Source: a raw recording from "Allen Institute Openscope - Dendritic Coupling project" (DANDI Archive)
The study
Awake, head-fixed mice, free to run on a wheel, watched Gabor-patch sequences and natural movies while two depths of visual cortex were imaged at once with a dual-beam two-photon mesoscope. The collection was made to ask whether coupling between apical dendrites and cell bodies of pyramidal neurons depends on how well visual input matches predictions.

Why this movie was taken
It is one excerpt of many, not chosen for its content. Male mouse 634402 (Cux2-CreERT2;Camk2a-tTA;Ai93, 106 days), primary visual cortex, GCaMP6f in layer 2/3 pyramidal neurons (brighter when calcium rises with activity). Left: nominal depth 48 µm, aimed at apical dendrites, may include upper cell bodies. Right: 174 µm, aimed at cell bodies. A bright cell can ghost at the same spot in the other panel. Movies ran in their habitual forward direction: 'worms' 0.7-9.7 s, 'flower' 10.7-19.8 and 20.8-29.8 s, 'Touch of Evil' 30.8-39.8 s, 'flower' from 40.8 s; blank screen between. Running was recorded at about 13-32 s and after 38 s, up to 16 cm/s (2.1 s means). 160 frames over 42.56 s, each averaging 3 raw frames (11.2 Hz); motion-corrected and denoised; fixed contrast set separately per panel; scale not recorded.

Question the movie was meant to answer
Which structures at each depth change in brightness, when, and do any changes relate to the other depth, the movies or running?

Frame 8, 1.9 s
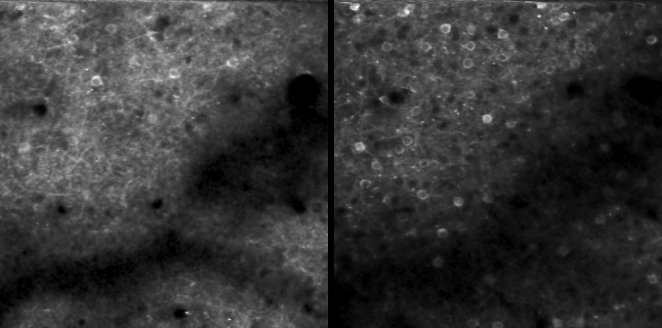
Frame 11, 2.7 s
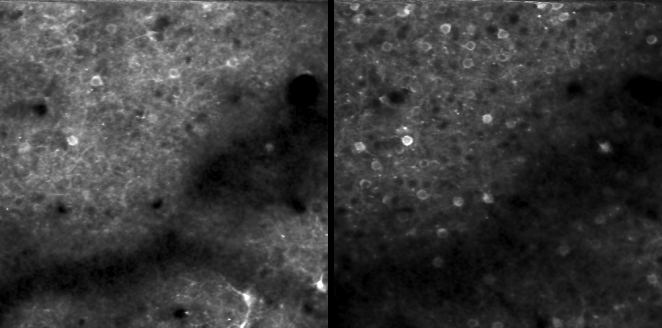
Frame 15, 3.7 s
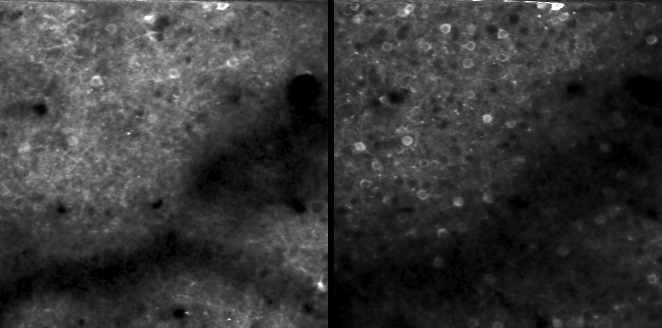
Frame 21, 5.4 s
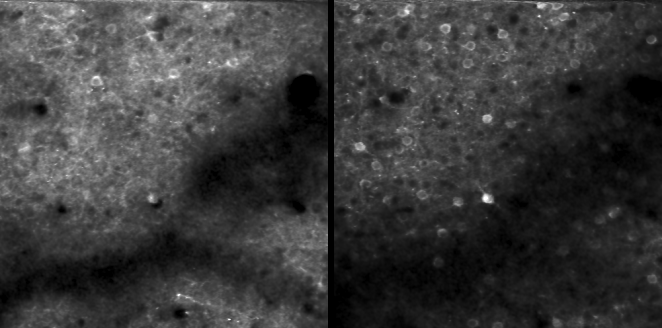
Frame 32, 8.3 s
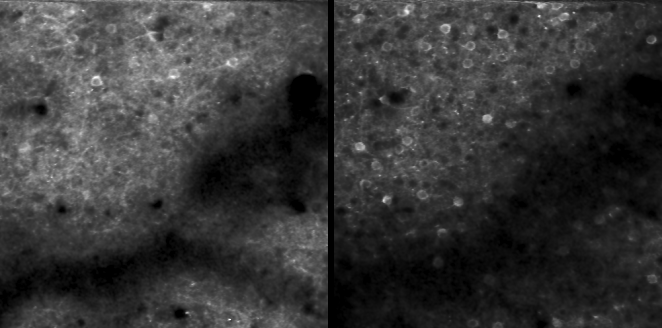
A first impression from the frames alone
An ordered sequence of cells and dendrites repeats about 10 s later, in passes listed as different movies. Seen: the first arbor and one deep soma light at 2.4-2.9 and 12.4-12.8 s. The second arbor follows each time. The irregular deep structure with short shallow segments lights at 4.8 and 14.7 s, the beaded dendrite at 5.4-5.9 and 15.0-15.8 s, and the lower soma at 7.8 and 17.7 s. The notes give a zero-delay pattern correlation of about 0.5 at each depth, while the two full 'flower' passes match poorly. Onset timing alone would not easily produce a match lasting 7 s into the movie but absent from the third pass. Inference: the first two passes may really share a clip (a label shift or table error), may share visual features, or may show a replayed internal sequence.

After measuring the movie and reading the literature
Same cell sequence under two different movie labels
In one recording of a mouse's visual cortex, 18 of the 19 cells and dendrites active in both of two movie passes fired at matching moments although the passes are labelled as different films; a wrong film label is the likeliest reason, but the stimulus log needed to prove it was not available.

The test that would settle this, comparing the stimulus log and photodiode with the film labels, could not be run. What follows is what the pixels show, and then an inference from it.

Mouse visual neurons fire sparsely but at fixed moments of a repeated film (PMC8397750), so the order in which cells light is close to a signature of the screen. Here the same order appears in two successive passes carrying different film names.

The repeat is real. A shallow arbor, a vessel-shadow soma, an irregular deep structure, a beaded dendrite and a lower soma peak at 2.0/1.8, 2.0/2.1, 4.1/4.2, 4.9/4.7 and 7.0/6.9 s after the two onsets. Of 19 units active in both passes, 18 match within half a second, against at most 5 when one pass is shifted. Removing the most influential 1.5 s leaves 11 against 5. It is partial: 27 of the 46 units active in pass 1 are silent in pass 2, the second arbor fits poorly, the deep soma also fires in pass 3, and pattern correlation is about 0.3 and not 0.5. Frames are not duplicated.

The best yardstick is rec_15985553, from another mouse. There 3 of 3 same-label pairs match at several moments and 0 of 7 different-label pairs do; the shared fraction is 0.16-0.34 against 0.02 or less. The disputed pair scores 0.23, like a repeat of one film. Among 25 different-label pairs in four recordings it is the only one that holds at both thresholds and survives deletion.

Several results weaken the step from there to a wrong label. Outside the control recording, 0 of 4 same-label pairs match robustly, so the poor match of the two flower passes says little. The apparent label conflict in rec_15984688 rests on one shared moment and is withdrawn. A weak worms-flower match in rec_15984044 keeps shared film features possible. No one- or two-row shift repairs every file, and activity could not identify the film.

A wrong film name on at least one of these two passes remains the simplest account, at about 60%, for this recording only. Shared features come next. Running cannot create the sequence, because the mouse was still in the first pass. Replay is not excluded, but nothing requires it. Averaging, denoising and crosstalk would not be expected to copy a sequence across ten seconds; a misread table could mislabel it.

The searches found no paper for this dandiset and no report of the mismatch. The practical lesson is to check the stimulus table for this session before making film-specific claims from it.

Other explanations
1) Labels right; 'worms' and 'flower' share visual features for these cells (about 18%). For: a weak worms-flower match in rec_15984044, same mouse, another area (deep pattern r 0.22; 3/7 units, null 2). Against: no worms-flower match in rec_15985553 (2/7, 1/14, 1/10; null 2, 4, 3), and several moments over 7 s would all have to coincide. Test needed: the film files; not available.
2) Labels right; behaviour or arousal (about 7%). Running was 0 in pass 1 and began in pass 2, so it cannot generate the shared sequence; it could help explain why pass 3 differs. Pupil and eye position not available.
3) Labels right; internal replay or carry-over from pass 1 (about 8%). Against: locked to onset within about a frame at unchanged speed and not seen in passes 3-4. Not directly testable here: no pass preceded by a different film without the same label question.
4) Chance or image artefact (about 7%). Frames not duplicated; matches exceed shift nulls by more than twofold; ghost removal leaves 14/14; Gabor 0 of 16. The Gabor control is weak, because its 1.5 s cycle does not divide the 10 s windows. The pair was picked by eye, though it stands out among all 25 different-label pairs.

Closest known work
Nearest opened: PMC8397750 (passages read). Mouse V1 calcium imaging with a repeated Touch of Evil clip; neurons fire in sparse episodes precise in time. Same: sparse cells at fixed movie times on repeats. Differs: many repeats of one known movie. What is left as new is only the conflict between this repeat and the film labels in one excerpt.
PMC10619982 (passages read): most mouse visual neurons are movie-selective, also for a scrambled movie. Differs: Neuropixels, no dendrites, no label conflict.
PMC10860604 (opened, term search only): related two-depth OpenScope study; no match for the movie terms.
PMC10192216 (not opened, abstract): related soma/dendrite dataset.
PMC12330691 (passages read): reuse of DANDI data and errors in handling timestamps and metadata; the passages do not address this dandiset's labels.

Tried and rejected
Duplicate or spliced frames (none). Dark-pixel or global brightness as a film fingerprint (dominated by slow signals, unusable). Neuropil tiles (mostly undefined values). Naming the clip by cross-animal profile (uninformative; the control's first flower pass correlates only 0.32 with a flower mean that includes it). Fixed row shift of labels (does not fit all files). Support from rec_15984688 (passes 1, 3, 5): withdrawn after the deletion test. Unmerged counts in rec_15984044 (worms-flower 10/10 and 15/19, Touch of Evil pair 14/15): they shrink to 3/7 and 8/12 after merging linked regions, and the Touch of Evil pair then rests on one moment.

Could processing have made the repeat? Averaging 3 raw frames and denoising can blur times by a fraction of a second and the excerpt limits us to four full passes, but neither would copy activity across 10 s; local denoising was not tested on raw data. Crosstalk duplicates cells across planes, not across time. Excerpting could give wrong labels if the table was misread; that is part of the favoured explanation.

